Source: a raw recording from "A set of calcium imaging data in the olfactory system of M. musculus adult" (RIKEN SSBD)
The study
The authors use in vivo two-photon GCaMP imaging of sensory neurons, their axon terminals in glomeruli, and mitral/tufted cells, to compare activity during nasal airflow and during odors at several dilutions.

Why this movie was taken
It is one recording of many in the collection, not chosen for its content, so it may be uneventful. A tracheotomized living mouse gets artificial sniffing (one cycle per 0.6 s, inferred) and ethyl hexanoate 1:100 (inferred from the file label) for 12 s. Onset, about 55 s, is inferred, not recorded; this would put the end near 67 s. GCaMP3 (brighter when calcium rises) is in mitral/tufted cells, probably dendrites in glomeruli (inferred). Both panels show the same 366 x 24 µm strip, 0.66 µm per displayed pixel. Top: fluorescence, gray. Bottom: dF/F against the mean of 48-53 s: black no change, red +30%, yellow +80%, white +150% or more, blue -25%, cyan -50%. 276 frames, 0.101 s apart, each the mean of 3 scans, cover 48.0-75.8 s of 81 s. The 4 µm blur limits fine detail; detector offset is not subtracted, and motion and bleaching are not corrected.

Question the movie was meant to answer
Does fluorescence in this strip change around the odor period or with the sniff cycle, and if so where, when and in which direction?

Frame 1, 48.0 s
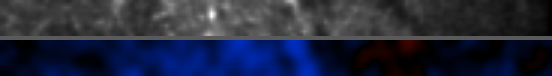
Mitral and tufted cells, the bulb's output neurons, carry GCaMP3 here, and the labelled neuropil is probably their dendritic tufts inside several neighbouring glomeruli. In the olfactory bulb generally, each glomerulus collects sensory axons expressing one odorant receptor. Those axons release glutamate onto the tufts, while local interneurons inhibit both partners, so an odor can raise calcium in one glomerulus and lower it in the next. Air movement without odor also drives sensory neurons in time with sniffing, thought to be partly mechanosensory (PMC7378796), so sniffing alone can drive the circuit rhythmically. Tracheotomy separates nasal airflow from breathing, which lets the experiment ask what ethyl hexanoate adds to, or takes from, this airflow-driven activity.

The odor is not expected for about 7 s, so the tissue is in its pre-odor state, with artificial sniffing presumably running. The brighter, fine-textured neuropil sits about 10-15% below its own 48-53 s average up to its border with a darker gap, which may separate glomeruli. Neuropil beyond that gap is near its average. The cells may therefore be between sniff-driven calcium peaks, with regions differing in phase or coupling, but one frame cannot separate this from slow drift, tissue motion or noise.

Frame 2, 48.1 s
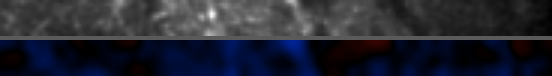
The dim, fine-textured neuropil moves back toward its own 48-53 s average within 0.1 s, its deficit shrinking from about 12% to about 5%. If this is calcium, the mitral and tufted dendrites may be starting the rising phase of a sniff-driven cycle: airflow-excited sensory axons would release glutamate, depolarize the tufts and let calcium in. GCaMP3 can begin to brighten this quickly, and a 0.6 s sniff spans about six frames, so a real rhythm should make the same neuropil rise and fall again within the next several frames.

One step could equally be noise. Sideways tissue movement is a poor explanation, because the bright spots and the border process shift by only about 0.1 µm while the whole territory brightens, but a focus change remains possible. Neuropil beyond the dark gap stays within a few percent of its average, so it shows no opposite response. Odor is still about 7 s away, so it cannot be the cause.

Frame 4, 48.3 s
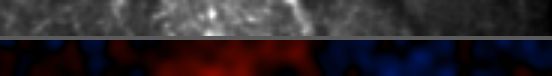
The mitral and tufted dendrites of the bright neuropil appear to be in the rising phase of a calcium transient. Their GCaMP3 signal climbs in successive steps over 0.2 s, from about 5% below the 48-53 s average to about 7% above it, a gain of nearly 20% since the first frame. The rise fills nearly the whole territory and stops near the dark gap, as expected if tufts in one glomerulus share input from the same receptor-defined axons. A sniff-driven burst of glutamate release is a plausible cause, since odor is still almost 7 s away.

The bright spots and the process along the border hold their places while the tissue between them brightens, which again argues against sideways displacement; a focus shift remains possible. Neuropil beyond the gap slips slightly below its average, which could reflect a different sniff phase or local inhibition, but is close to noise. A fall within the next few frames would support a 0.6 s rhythm.

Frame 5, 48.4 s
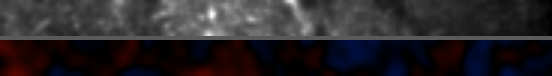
The mitral and tufted dendrites start to lose their shared excess: GCaMP3 in the bright neuropil eases from about 7% to about 2% above its 48-53 s average within 0.1 s, the first step of a possible falling phase. If the sniff-driven burst of glutamate has ended, the dendrites would now be clearing calcium.

The speed is compatible with the indicator. In purified protein at body temperature a derivative of GCaMP3 is reported to be 40-fold faster, with a 3.3 ms decay half-time (PMC4630588), which puts GCaMP3 itself at roughly 0.1 s, although calcium clearance inside dendrites adds to this. A brief focus change, probably from pulse or breathing of the tracheotomized animal, could also brighten and dim a whole territory together while its spots and border process stay in place. Tissue beyond the gap stays patchily near or just below average, with no coordinated response. Sniff-driven calcium would need to recur every six frames or so. Odor is still over 6 s away.

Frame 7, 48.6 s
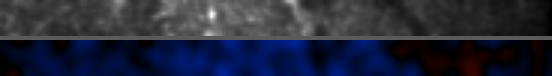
The mitral and tufted dendrites may be completing one sniff-paced calcium cycle. GCaMP3 across the bright neuropil continues down to about 9% below its average, close to the low state seen at 48.0 s, about one inferred sniff earlier. The fall has taken three frames from the 48.3 s peak. Between airflow-driven bursts, glutamate release would wane and dendrites would clear calcium, perhaps helped by local inhibition.

The dip also crosses the dark gap into the nearest neuropil, about 7% below average, unlike at 48.0 s, and faintly includes the far flank of the bright territory; the dimmest tissue shows only mixed, noise-level change. This spread suggests either input shared by several glomeruli or a focus shift, since spots and border process stay in place. Breathing could have a similar period. One cycle cannot establish a rhythm; odor is still over 6 s away.

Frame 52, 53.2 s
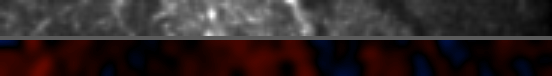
The mitral and tufted dendrites are still in their pre-odor state, and their fluctuation is now clearly rhythmic. GCaMP3 in the bright neuropil falls from about 8% above its 48-53 s average to about 8% below it, then climbs over about 0.3 s to a peak at 53.1 s, about 0.6 s after the previous high. The same swing of about 8% either way has repeated every 0.60 s since 48 s, which matches the inferred sniff period, rules out random noise and shows no sustained gain or loss.

Neuropil just beyond the dark gap has a much weaker ripple of 2-3% that trails by a little under 0.1 s: it stays high while the bright territory falls. This lag revives the idea of different sniff phases, and may explain why the 48.6 s dip spanned the gap. Different receptor inputs, or local inhibition, could delay one glomerulus. Sideways motion is a poor explanation, since the tissue wanders by only about 0.1 µm and not in step with the signal, so calcium paced by airflow is the better reading. Breathing that changes the focus could still produce a rhythm and a lag. Odor is expected in about 2 s.

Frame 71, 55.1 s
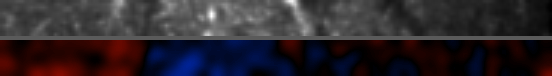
The mitral and tufted dendrites keep cycling at about the inferred sniff period, and a neighbouring territory has just moved out of step. GCaMP3 in the bright neuropil bottoms out about 12% below its average at 54.6 s, peaks about 7% above at 54.9 s, and is falling again. The neuropil on its far flank, away from the dark gap, has so far rippled by only about 2%, trailing the bright territory by about 0.1 s. It now climbs to about 6% above average, and 10% along the process near its border, as the bright territory drops to 5% below.

The split follows a visible tissue border, as expected if two glomeruli with different receptor inputs are driven at different sniff phases; lateral inhibition could sharpen it. Focus motion still competes, because tissue of different structure can change oppositely, even though spots and border process stay in place.

Odor may just be starting. The bright territory's dip belongs to the existing rhythm. The flank's rise comes when its own small ripple would crest, but along the process it is about twice anything seen there in the previous 7 s. It could be the foot of a response, if it persists over later cycles.

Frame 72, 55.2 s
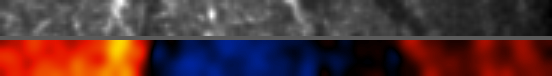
The mitral and tufted dendrites of the flank territory are probably starting their odor response. GCaMP3 there jumps within 0.1 s from about 6% to roughly 25-50% above its average, and to 55-75% along the process near its border. That far exceeds the pre-odor ripple of about 2% in this territory, so sniff phase alone does not explain the rise. Ethyl hexanoate probably excites sensory axons feeding this glomerulus, whose glutamate depolarizes the tufts and opens calcium channels.

The rise stops abruptly at the tissue border. The bright territory stays about 9% low, no deeper than in its ordinary troughs, so odor-driven inhibition is not shown. The dimmest tissue, far beyond the dark gap, leaves its baseline in the same frame, rising coherently by about 13%, a smaller response so far. Focus motion could add to the change, but it poorly explains so large a gain on one side only. Since odor onset is inferred, the response must outlast this sniff to be convincing.

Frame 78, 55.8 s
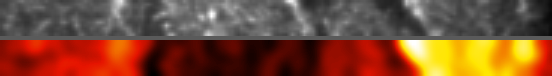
The mitral and tufted dendrites of the dimmest territory, beyond the second dark gap, are giving the strongest response so far, having overtaken the flank. Their GCaMP3 signal climbs in about 0.3 s from about 13% to 70% above average, and then holds at 70-80% through 55.8 s, near 150% along the border process. Ethyl hexanoate probably strongly excites the receptor axons feeding this glomerulus, with calcium entry or slow GCaMP3 decay bridging the gap between sniffs. A focus shift poorly explains a plateau confined by that border.

The flank behaves differently: it peaks at about 45% at 55.3-55.4 s, falls to about 20%, then turns up again at 55.8 s, about one sniff after its jump. That suggests a sniff-locked odor response.

The bright territory swings from its trough to just under 30% at 55.5-55.6 s and falls again, its largest peak so far, while the neuropil between the gaps follows 0.1-0.2 s later. Their rhythm continues, raised well above its pre-odor size, without evident inhibition.

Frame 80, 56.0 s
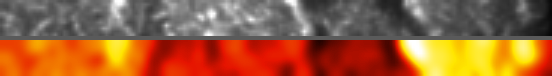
The flank's mitral and tufted dendrites repeat their response about one sniff after the first, which meets the test I set at 55.2 s. Their GCaMP3 signal climbs from about 25% to 45-55% above average, and to about 80% along the process near the border, with most of the gain in the first 0.1 s. Each artificial sniff probably delivers a fresh pulse of ethyl hexanoate to the axons feeding this glomerulus.

The bright territory follows about 0.1 s later, rising mainly in the last step to about 25-30%. Its preceding trough stayed about 8% above average, where pre-odor troughs lay about 6-12% below, so its floor has risen: a weak odor excitation added to the airflow rhythm, or residual calcium, is more likely than inhibition. Neuropil between the gaps sags slightly, again out of step.

The strongest territory keeps its plateau, near 80% and a little higher than at 55.8 s, suggesting sustained input or indicator saturation smoothing out the sniffs. Such different, border-limited timing makes one shared focus shift an unlikely explanation.

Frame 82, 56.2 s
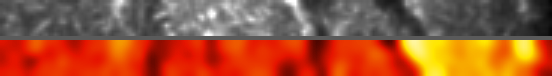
The mitral and tufted dendrites of neighbouring glomeruli appear to pass through the same sniff one after another. The flank leads and is already declining, its GCaMP3 signal falling from about 45-55% to 25-35% above average. The bright territory crests at 56.1 s near 35-40%, about one sniff after its last peak, and then eases. Neuropil between the gaps climbs throughout, from about 20% to nearly 40%, as its neighbours turn down. This repeats the order of the previous sniff.

The order is not a fixed property of each glomerulus, however. Before odor the flank's faint ripple crested about 0.1 s after the bright territory; now it crests about 0.1 s before it, while the bright territory has kept its own timing. Odor has therefore advanced the flank by about 0.2 s, a third of a sniff, probably because receptor-driven input arrives earlier in the cycle than the airflow-driven input it replaces or outweighs. Signals now stay above average between peaks, consistent with odor drive or leftover calcium.

The strongest territory sags for the first time, mostly in the last step, to about 65-70%. Full indicator saturation, which I raised at 56.0 s, is therefore less likely; its dendrites may also follow the sniff, with a shallow ripple on sustained calcium. A rebound at the next sniff would separate that ripple from early adaptation.

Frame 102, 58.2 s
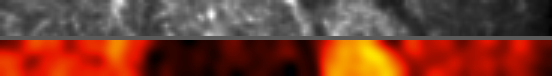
The odor response is being redistributed among neighbouring glomeruli while sniff pacing continues. The strongest territory's mitral and tufted dendrites have lost their plateau of about 70-85%: their GCaMP3 signal now ripples with each sniff, cresting near 55% at 57.8 s and sinking to about 20% at 58.2 s. The 56.2 s alternatives are therefore both supported, because a sniff-linked ripple rides on a response that is declining early. Receptor adaptation, weaker glutamate release or growing inhibition could cause this decline.

The neuropil between the gaps goes the other way, from nearly 40% to a sustained 50-65%, cresting last in the sniff at 58.0-58.1 s. It may receive slower-building odor input, or calcium may accumulate across sniffs. In other work on glutamate release onto these dendrites, raising odor concentration makes strongly driven glomeruli adapt and recruits slowly growing responses in weakly driven ones (PMC8059884), so both patterns can originate in the input. These opposite, border-limited trends argue against general bleaching, though slow focus drift could contribute.

The flank still peaks near 45% and falls to about 20%, showing little adaptation. The bright territory's peaks have eased from about 38% to 27%, with troughs still about 7% above average, so its extra drive is waning but has not gone.

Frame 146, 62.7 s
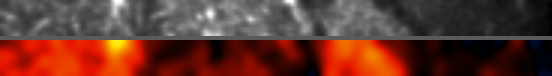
The odor response has become sharply selective: some glomeruli keep responding while the first strong responder has lost nearly all its excess calcium. The dimmest territory's mitral and tufted dendrites, at 70-85% soon after odor onset and still 20-55% around 58 s, now move between about 2% below and 5% above their pre-odor average. They are not silent, since a sniff-locked ripple of about 4% survives that was absent before odor. Odor should last until about 67 s, and the other responses persist, so this glomerulus has probably adapted or been inhibited. Receptor desensitization, presynaptic inhibition and depolarization block of its sensory axons are all possible; strongly driven glomeruli elsewhere adapt already at the level of glutamate input (PMC8059884).

The flank still pulses from about 15-20% to 40% each sniff, with little adaptation. The neuropil between the gaps has eased from 50-70% to roughly 40-50%, so calcium there is no longer accumulating; its weak ripple suggests sustained input or slow clearance. The bright territory is back near its pre-odor swing, from about 5% below to 10-15% above average, still about 0.1 s behind the flank. Sniff timing therefore survives, while response strength adapts glomerulus by glomerulus. Bleaching cannot explain such unequal changes, though slow focus drift may contribute.

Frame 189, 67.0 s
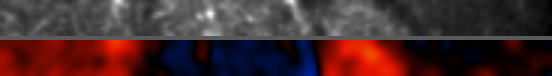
The mitral and tufted dendrites enter the expected end of the odor with two glomeruli still responding, though more weakly in one. In the neuropil between the gaps, GCaMP3 has dropped from roughly 40-50% to a swing between about 15-20% and 30-35% above average. Its sniff ripple is therefore clearer as the sustained part fades, probably because odor drive is adapting or inhibition is growing, so less calcium is left over between sniffs. It stays nearly opposite in phase to the flank, which adapts little and still pulses from about 15% to 35%.

The bright territory's whole cycle has shifted down by roughly 10%: peaks have fallen from 10-14% to 2-5% above average, and troughs from about 5% to about 12% below. Its swing is only slightly smaller, so the airflow-paced drive persists while the underlying calcium level sinks, perhaps from adapting odor drive or from lateral or presynaptic inhibition. Steady bleaching is less likely, since the same territory was flat for the 7 s before odor; odor-related focus drift could contribute. Recovery after odor would favor inhibition. The first strong responder stays near baseline, with only a faint sniff ripple of about 4%.

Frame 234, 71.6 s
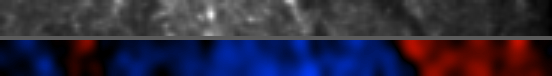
The output dendrites leave the odor glomerulus by glomerulus, and one keeps responding for about 3 s after it stops. The flank's mitral and tufted dendrites lose their last pulse within about 0.5 s of 66.8 s, as expected once sniffs carry clean air. In the neuropil between the gaps, GCaMP3 instead rises, from about 15-35% to 35-40% at 67.2-67.8 s, then declines through about 10-20% near 69 s and reaches average only at 70.2 s. Such a tail is too long for indicator decay alone. Release from odor-period inhibition, or input that outlasts the odor, are possible causes; elsewhere some glomeruli receive glutamate that returns only slowly after odor offset (PMC8059884).

The bright territory did not recover, which was my test for odor-driven inhibition. It keeps its sniff rhythm but now cycles between about 7-10% and 18-19% below average, and by 71.6 s the neuropil between the gaps has also sunk to about 12% below.

The first strong responder goes the other way. It first dips to about 5% below average at 67.5-68.5 s, then rises from about 69.5 s to about 12% above, and near 20% along its border process, as that neighbouring tail ends. Its axons may be recovering from adaptation or block, or lateral inhibition may be lifting. The same tail, dip, rise and lasting deficit recur in three replicate recordings of this field, so random focus drift or bleaching is a poor explanation, although an odor-locked tissue movement is not excluded.

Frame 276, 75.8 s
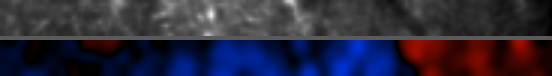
The output dendrites are in a steady post-odor state about 9 s after the expected odor end, paced by airflow alone. GCaMP3 in the bright territory's mitral and tufted dendrites still cycles every 0.6 s, between about 6-13% and 20% below average, bottoming at 75.5 s and recovering by 75.8 s. Its swing is about 5% either way, down from 8% before odor. The neuropil between the gaps sits flat at about 12-16% below average, having lost its weak pre-odor ripple. The flank lies near its average with a ripple of only about 1%, which again trails the bright territory by about 0.1 s. It led that territory during odor, so its timing has returned to the pre-odor pattern, which shows the earlier lead depended on odor; the ripple is faint, though.

The first strong responder stays about 10-12% above average, and 10-20% along its border process. A brief rebound should have faded over 4 s, so this looks like a lasting after-response. Its raised pattern resembles the pattern of its odor response, and replicate recordings of this field repeat both the excess and the bright territory's deficit while starting from comparable brightness. Random focus drift or permanent bleaching is therefore unlikely, but the circuit cause of either shift is not shown.

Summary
Mitral and tufted dendrites, probably in four neighbouring glomeruli, report calcium through GCaMP3. In the bulb, each glomerulus receives axons carrying one receptor type, and local inhibition shapes transmission.

Before odor (48.0-55.1 s), the bright territory's dendrites cycled every 0.60 s by about 8% either way, with weaker, slightly later ripples in its neighbours. This is probably airflow-driven. At 55.2 s the flank's dendrites jumped to about 35% above average, then pulsed with each sniff to 40-50%. The dimmest territory started in the same frame, reached 70-85% by 55.8-56.0 s, fell to 20-55% near 58 s and was near baseline by 62.7 s, keeping a ripple of about 4%. The neuropil between the gaps built up to 65-70% by 58.5 s, then declined. The bright territory was briefly boosted to 38%, then its whole cycle sank.

The kymograph, sampled along the process at the flank's border, shows pulsing until about 67 s, then loss within 0.5 s. The neuropil between the gaps instead rose again to about 40% and took until 70.2 s to reach average. The far territory dipped, then settled about 11% above average, while the bright and between-gap territories ended about 14% below.

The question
Yes: fluorescence changes clearly with odor and with the sniff cycle. Odor-period increases begin at 55.2 s in the flank and far territory, follow within about 0.3-0.4 s in the bright territory and between the gaps, and keep building between the gaps until about 58.5 s. The flank's response spans about 55.2-67.0 s, supporting the inferred odor times. The bright territory rises only modestly, to 38% at 56.1 s, and later falls below average; odor-driven inhibition is unproven because it does not recover within the movie.

Sniff-period modulation is strong in the bright territory throughout and in the flank during odor. The bright rhythm keeps its timing through odor onset and stays locked to the flank's odor pulses, which must follow inhaled odor, so it follows the artificial sniff rather than independent breathing. Lateral motion is about 0.1 µm before odor and not in step with the signal. No sniff trace was recorded, and sniff-locked focus change is not fully excluded.

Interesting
1. Neighbouring glomeruli adapt differently: the flank pulses for 12 s, while the far territory loses nearly all its excess within about 7 s and the between-gap response builds slowly. Published glutamate imaging shows both strong adaptation and slow recruitment at the input (PMC8059884), but receptor adaptation, presynaptic inhibition and depolarization block of axons remain open here. The difference is certain and recurs in three replicates. Dilution series, axon imaging and GABA-B blockade could separate the causes.

2. Odor shifts the flank's sniff phase. It crests about 0.1 s after the bright territory before odor, about 0.1 s before it during odor, and after it again once odor ends, an advance of about 0.2 s that recurs in all replicates. Such a shift could help encode odor identity. The flank's pre-odor ripple is only about 2%. Faster imaging with a recorded sniff trace, varied sniff rates and inhibitory blockers would test the mechanism.

3. The circuit keeps changing after odor. The between-gap response outlasts odor by about 3 s; the far territory dips and then rises above its pre-odor average as that tail ends, while the bright territory stays low. All of this recurs in the replicates, so random focus drift and bleaching are unlikely. Release from inhibition, recovering axons and lasting suppression are guesses. Blank trials, a calcium-insensitive reference label, longer recording and axon imaging would help.

